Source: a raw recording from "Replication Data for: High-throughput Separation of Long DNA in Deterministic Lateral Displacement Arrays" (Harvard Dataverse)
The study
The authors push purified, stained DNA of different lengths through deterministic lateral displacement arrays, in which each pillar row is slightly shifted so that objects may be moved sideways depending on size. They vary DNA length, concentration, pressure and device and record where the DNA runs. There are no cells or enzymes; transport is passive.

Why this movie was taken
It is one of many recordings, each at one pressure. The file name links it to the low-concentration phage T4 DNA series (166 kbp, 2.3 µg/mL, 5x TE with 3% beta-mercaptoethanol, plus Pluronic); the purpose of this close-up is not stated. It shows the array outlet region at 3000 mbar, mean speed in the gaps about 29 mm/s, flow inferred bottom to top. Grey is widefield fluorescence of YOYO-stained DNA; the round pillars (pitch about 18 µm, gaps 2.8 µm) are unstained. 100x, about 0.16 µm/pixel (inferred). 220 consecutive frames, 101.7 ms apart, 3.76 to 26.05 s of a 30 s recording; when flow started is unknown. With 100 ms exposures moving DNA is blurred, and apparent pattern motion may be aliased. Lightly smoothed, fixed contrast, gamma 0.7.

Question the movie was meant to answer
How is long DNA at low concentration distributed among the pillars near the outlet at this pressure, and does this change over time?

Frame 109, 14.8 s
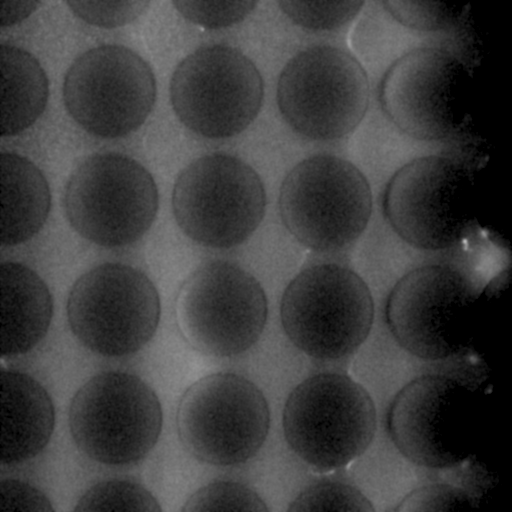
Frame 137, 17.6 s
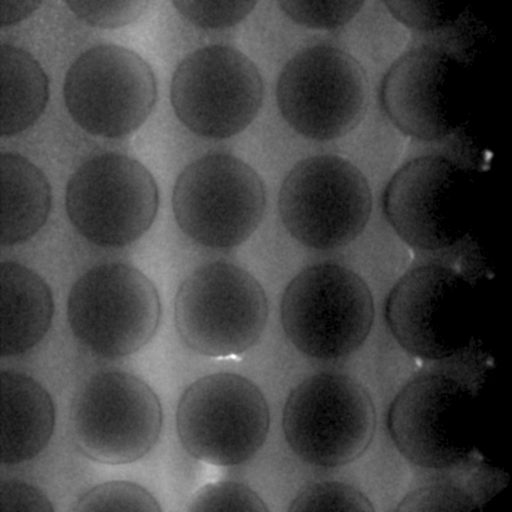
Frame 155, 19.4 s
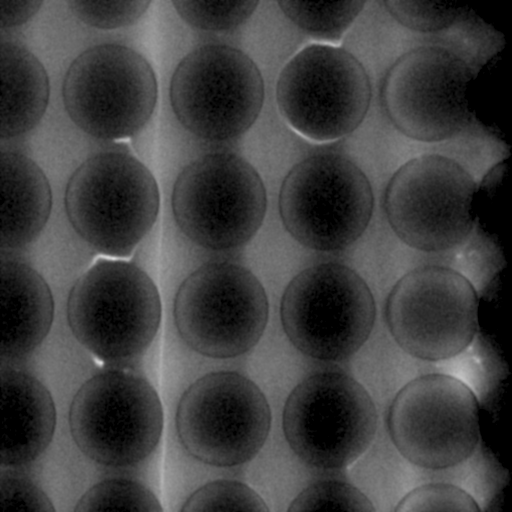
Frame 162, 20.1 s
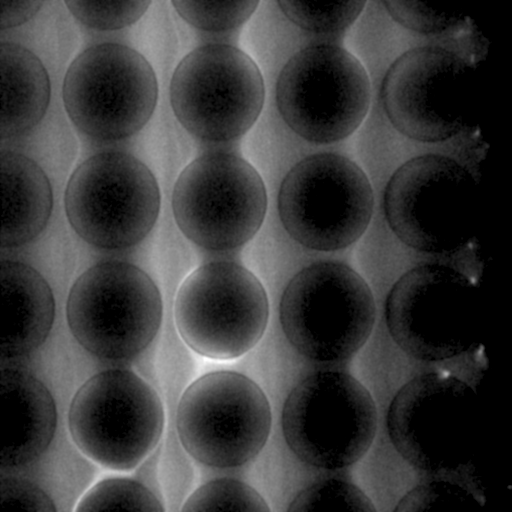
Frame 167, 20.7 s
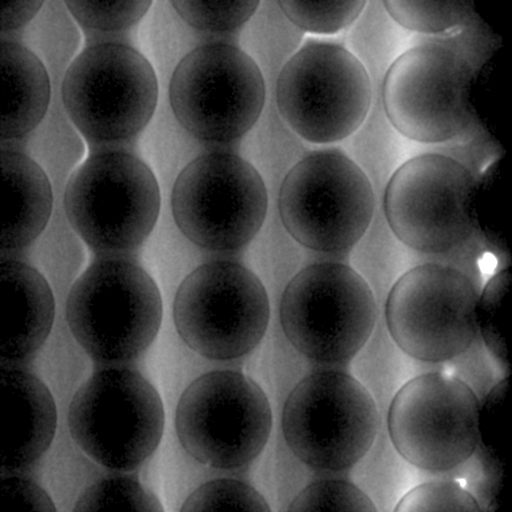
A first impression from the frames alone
Narrow DNA threads run along whole columns, already before the focus change. Seen: a thin wavy thread follows the margin-facing flank of the second column past several rows at 12.6 s. Weaker pieces lie on third-column margin-facing flanks or between the third and fourth columns at 8.8, 13.2 and 17.6 s. Straight mid-lane threads appear at 15.2 and 19.4 s, and wavy sheaths at 20.6-21.0 s. The notes report such threads only from 19.4 s, so refocusing did not create them. Known: at about 29 mm/s fluid crosses the view in milliseconds, so a line that stays sharp over a 100 ms exposure needs a laterally stable source or a held chain. Inference: tangles held upstream may spin off DNA along single streamlines that stay narrow over many pillar rows, or end-to-end entangled filaments longer than one T4 chain may be tethered upstream. Either would be transport in filaments rather than as a solution of separate coils.

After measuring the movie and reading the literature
Brief DNA lines along pillar columns
In fast flow of dilute DNA past round pillars, 38 thin bright lines were counted along pillar columns before the focus change, nearly all gone by the next 0.1 s frame; they are best read as blurred trails of moving DNA rather than tight, held chains, but what feeds them was not seen.

The tests that would decide the cause could not be run: this is a single movie, with no DNA-free or short-DNA control, no short exposures and no upstream view. One test that could be run came out against part of my reading: before the focus change, lines on pillar flanks are continuous through the narrow gaps in only 12 of 30, no better than the inverted-image control (7 of 16).

Long phage DNA was pushed at about 29 mm/s past round pillars. The first reader saw thin threads along pillar columns before the focus change and proposed DNA spun off along streamlines, or long tethered filaments.

The lines are there. In the pockets between pillar rows, frames 21-150 hold 40 lines aligned over at least four of five rows, against 5 in the inverted movie and 7 with rows shuffled in time. All precede the focus change. They are commoner during it, and after frame 171 the controls fire too often for safe counts. Of 38 within the four lanes, 21 lie on the margin-facing flank, 7 on the other and 10 mid-lane; the side bias is suggestive only.

They are brief. Two of 40 recur at the same place in the next frame, no more than at longer lags; with a background that keeps longer-lived lines, 1 of 28. Injected two-frame lines were recognised in 17 of 21 and 25 of 25. A lasting source whose line wanders sideways is not excluded.

In the pockets, 28 of 38 sag at least 1.6 um inward, where a taut chain should run straight (inference). Nine of 10 early mid-lane lines continue through the gaps, against 21% by chance. Six traced lines bow roughly as a Stokes model predicts, but frames 40, 98, 113 and 137 fit poorly, and sideways drift is smaller than passive flow predicts. I read the lines as trails of moving DNA. The 100 ms averaging would itself turn any passing object into such a line, and widefield depth summing adds haze, so a line is not evidence of a long filament. Liquid crosses the view in 4-5 ms mid-lane but 24-170 ms near walls in the model.

What feeds them is untested. The six strong lines checked hold 0.7-1.5% of lane light, by a rough estimate several T4 molecules; fainter ones may be single. Clumps in view predict lines weakly, and the brightest not at all.

The source paper calls the dilute stream stable up to 2 bar. The nearest work opened, PMC10893274, reports DNA blobs shed along columns in semidilute DNA. What remains new is only such brief lines in a nominally dilute sample.

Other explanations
1. Taut tethered chain or end-to-end filament. For: frames 88 and 138 start at a bright hooked-looking piece; stretched stained T4 (about 60-70 um, established knowledge) nearly spans the 82 um view; early flank continuity through gaps is unproven. Against: 2 of 40 recur next frame; 28 of 38 sag into pockets. The gap test cannot decide this: a taut chain would also pass close to the pillar edge in the gap. A tether shorter-lived than a frame, or slack, is not excluded. 0.12.
2. One ordinary T4 coil streaking past (a form of the best reading). Against: estimated 0.07-0.3% of lane light, six strongest lines 0.7-1.5%. These were the brightest; faint lines could be single molecules. 0.2 for a typical line.
3. Refraction or focus lines at pillar edges. Against for mid-lane lines (10 of 38; 9 of 10 continuous) and by the sign and shuffle controls. Not excluded for some flank lines or for late sheaths after frame 171, where inverted counts are high. 0.1 for early lines as a group.
4. Elastic instability focusing DNA into streams: known in semidilute DNA; this sample is C/C* about 0.06 and called stable up to 2 bar. Untested. 0.1 as contributor.

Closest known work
Nearest: PMC10893274 (opened, passages), same group: lambda DNA at 400 ug/mL, C/C* about 4; blobs grow in vortices at pillars, are shed, and trigger shedding down the same column; strands form diagonal streaks. Same: transient DNA structures along columns at high speed. Differs: semidilute. Left as new: one-frame lines in a nominally dilute sample (C/C* about 0.06); shedding itself was not shown here.
PMC10603618 (opened, passages): viscoelastic waves and vortex shedding in concentrated DNA.
PMC9611613 (opened): source; group motion suggested only at high concentration.
PMC4538384 (opened, passages): bacterial flocs on micropillars draw into streamers within a second; attached and bacterial.
Searches on hooking at posts and DNA clumps gave nothing closer.

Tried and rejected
Withdrawn from my first version: 'signal at the Stokes-predicted gap place in 70% of 44, 9% at the straight-line place'. For flank lines the 'straight' place lies inside a pillar, so it had to be empty, and 27 or so of the 44 were from frames 151-170; split early/late, the early flank lines do not beat the inverted control.
Free path tracing: inverted image scored nearly as high. Streamline warping: pillar-edge glow dominated.
Clumps in view as source: first test lacked row-matched control; with it, mean rank one row above a clump 0.60 +/- 0.02, below 0.495, chance 0.5; but for the brightest clumps 0.535 +/- 0.036, not different, and little two rows on. Clumps recur in the next frame in 23% against 6.7% by chance.
Sideways drift: went against passive flow, weakened by selection. No other movie offered.

